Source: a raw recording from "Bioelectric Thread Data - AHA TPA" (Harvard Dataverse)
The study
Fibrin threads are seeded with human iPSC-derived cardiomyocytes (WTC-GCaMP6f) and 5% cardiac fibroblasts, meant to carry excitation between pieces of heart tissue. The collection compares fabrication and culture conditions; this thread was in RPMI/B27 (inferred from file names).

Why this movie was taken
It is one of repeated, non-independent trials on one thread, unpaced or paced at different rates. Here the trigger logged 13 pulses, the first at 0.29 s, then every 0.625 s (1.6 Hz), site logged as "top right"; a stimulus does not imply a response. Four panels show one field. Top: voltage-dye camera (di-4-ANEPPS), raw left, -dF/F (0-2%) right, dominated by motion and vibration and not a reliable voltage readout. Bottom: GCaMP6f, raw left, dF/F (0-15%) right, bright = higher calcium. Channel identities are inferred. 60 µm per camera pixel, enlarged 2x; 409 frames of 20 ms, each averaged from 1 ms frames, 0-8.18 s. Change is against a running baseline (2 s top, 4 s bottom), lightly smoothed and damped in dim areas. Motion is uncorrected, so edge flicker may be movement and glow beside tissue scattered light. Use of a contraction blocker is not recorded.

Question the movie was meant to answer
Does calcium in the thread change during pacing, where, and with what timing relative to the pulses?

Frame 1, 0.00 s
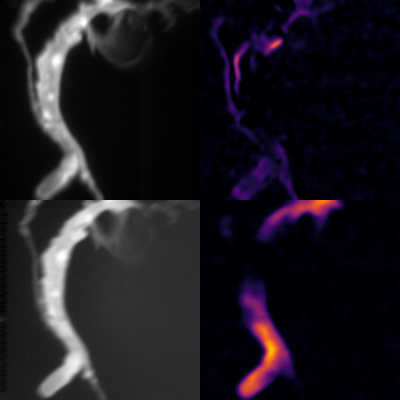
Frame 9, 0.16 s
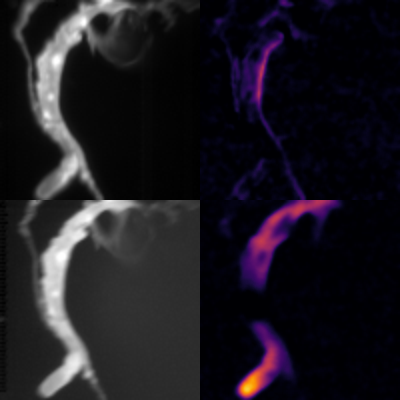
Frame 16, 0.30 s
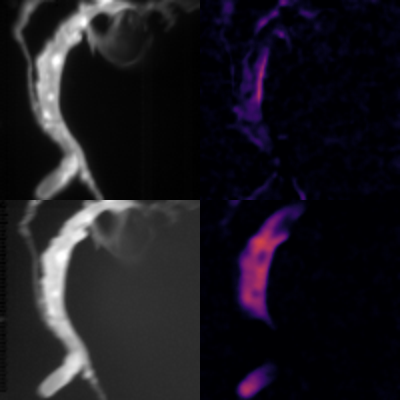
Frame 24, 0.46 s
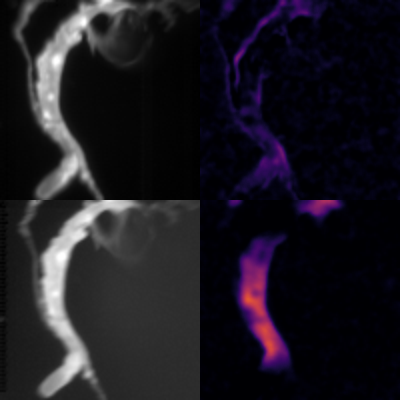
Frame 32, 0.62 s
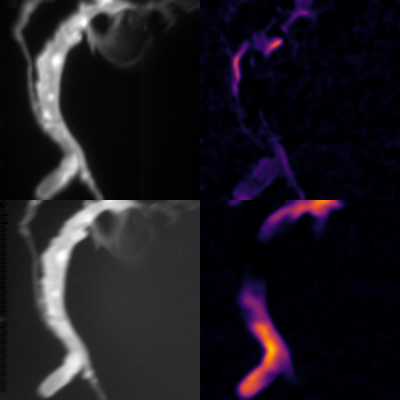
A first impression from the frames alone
Two calcium waves share a slow thread with only a short recovered gap between them. Seen: each wave takes about 0.75-0.8 s to cross, longer than the 0.625 s interval. The arm and the bend/stump are therefore raised together (0.00, 1.84, 6.24, 8.18 s), with about 1-2 mm of baseline tissue between them. The kymograph shows evenly spaced, parallel bands with no dropped or visibly alternating beat. The front moves at roughly 0.9 cm/s at 60 µm per camera pixel. Established: this is too fast for calcium diffusion and slow for cardiomyocyte tissue. Inference: the thread works close to its recovery limit, with each front entering tissue whose calcium cleared only about 0.1 s earlier. Per the earlier notes, the same thread conducts faster at 0.5 Hz, so part of the slowing is rate-dependent. A thread this slow would activate its far end a beat late, which matters for its use as a conducting bridge.

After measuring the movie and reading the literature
Two successive beats share one slow heart-cell thread
In one heart-cell thread, calcium waves paced 1.6 times per second travelled about a third more slowly than at 0.5 per second, so each wave was still crossing when the next one started, and the dark stretch between them was probably not fully rested.

What cannot be settled comes first. The fast trials all came later than the slow ones, only one thread was filmed, voltage is unreadable and no faster pacing was available. So the cause of slowing is inferred, and nothing here shows that the thread is close to block.

The wave pattern itself is solid. I timed the calcium upstroke along the thread, beat by beat. At 1.6 Hz, 13 fronts entered for 13 pulses, and 12 of 12 fully recorded crossings lasted longer than the 0.625 s interval (mean 0.743 s). The second 1.6 Hz trial agrees in 12 of 12 (0.734 s). Two stretches of thread are therefore raised together in 312 of 409 frames. Raw fluorescence gives the same timing, so neither frame averaging nor the change-from-baseline display creates the pattern.

At 0.5 Hz the same path takes 0.49 s in 8 of 8 beats, and fronts never overlap. Speed is about a third lower at the fast rate, in 5 of 5 segments, with no overlap between beats. Without that slowing each crossing would fit inside the interval. The calcium transient also shortens, half-decay falling from roughly 0.7 to 0.4 s. Unpaced beats start near the bend and spread both ways, so the fast pattern is driven by pacing. They are no faster than 0.5 Hz beats over most of the thread, which suggests a plateau but does not lengthen the rate curve.

The claim of a recovered gap fails as stated. The display subtracts a running baseline. In raw brightness the gap is narrower, and the quiet period is nearer 0.06 than 0.12 s. The floor lies above the 0.5 Hz floor by about 20% of a slow-rate transient uncorrected, or 41-55% after correcting for fading with four references. Speaking against it, a quiet trial also sits 14% high uncorrected, although not after correction. I call the rise probable.

Absolute speed is uncertain twofold: a 12 mm field on a 100-pixel camera implies 120, not 60, um per camera pixel, giving 1.8 rather than 0.9 cm/s.

The kind of behaviour is known. Human cardiomyocyte rings carry several waves at about 2 cm/s, slower than their resting-rate beats (PMC7070090), and restitution models explain how many fit (PMC7031392). Fibrin microthreads conduct at a few cm/s early in culture (PMC6004416). What is left is a paced open thread holding two beats with a probably raised calcium floor. The decisive tests are a return to 0.5 Hz after fast pacing, stepping rate to block, and voltage with contraction blocked.

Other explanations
1. Rundown, dye or light toxicity, or cooling with trial order. For: the 1.6 Hz trials are 017-018 and the 0.5 Hz trials 004-006; brightness falls over the series. Against: crossing is steady within each rate (0.491 and 0.486 s; 0.743 and 0.734 s), but these are near-neighbour trials, so the test is weak. About 0.17.
2. Spontaneous rhythm matching the pacing. Against: interval locked at 0.625 s and always from the pacing side in 24 of 24 complete beats; 2 of 2 unpaced beats start at the bend instead. Below 0.02.
3. Motion or running baseline makes the double wave. Against: raw panel gives the same crossing times. The baseline does exaggerate the dark gap. Below 0.03 for the waves.
4. Raised floor is gain drift. For: quiet trial 001 is 14% above 004 uncorrected. Against: four references all fell in the 1.6 Hz trials, so correction enlarges the rise; after correction quiet trials lie between -10% and +3%. About 0.25.
5. Calcium diffusion wave. Against: about 1-3 cm/s, pulse-locked; that speed indicates electrical excitation (established knowledge). Below 0.02.

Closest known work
Nearest: PMC7070090 (opened by passages). hiPSC-cardiomyocyte tissue rings with one to three calcium-imaged waves; about 2 cm/s at 2.4-3.3 Hz against 5.9 cm/s when beating slowly, attributed to rate. Same: several waves on one mm-scale tissue, slowing with rate, similar speed. Differs: closed ring, re-entrant rather than paced; no raised diastolic floor in the passages read. Left as new: a paced open thread, 1:1, with the floor measured between fronts.

PMC7031392 (opened): model of those rings; wave number, spacing and speed follow from restitution. Same principle; ring, not thread.

PMC6004416 (opened by passages): stem-cell cardiomyocytes on fibrin microthreads, calcium-derived speed 3.7 cm/s at day 7, 24 cm/s at day 21. Same construct type; no rate dependence or coexisting waves in passages read.

PMC13710728 (opened by passages): human engineered heart tissue, 1-3 Hz restitution, 39 to 21 cm/s and shorter calcium transients. Same kind of slowing, much faster tissue.

PMC4585316 (opened by passages): murine stem-cell strands, 5.5 cm/s; no two-wave pattern in passages read.

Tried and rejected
- Amplitude alternans: none above about 1% at four sites in each of 017 and 018; 5% positive control recovered as 4.3%.
- Averaging: the 20 ms frames cannot create a 0.25 s difference in crossing; per-beat fits, not only means, separate the rates.
- Display processing: front timing survives in raw; the depth and width of the gap do not fully.
- Misregistration: trials shifted by at most 1 display px; floor rise remains after alignment and per pixel. Single centreline points had given uneven values, including none at s=60.
- Background as sole gain reference: replaced by four references; result ranges 0.41-0.55 of a transient against 0.19-0.20 uncorrected. Background may include scattered thread light, so none is perfect.
- Linear overlap of 0.5 Hz transients predicts a 75-99% floor, far above measured; transients shorten rather than simply add.
- Within-trial fading (floor falls about 1.4% over 8 s at 1.6 Hz) works against, not for, a raised floor.
- Pixel scale from image noise: not settled.

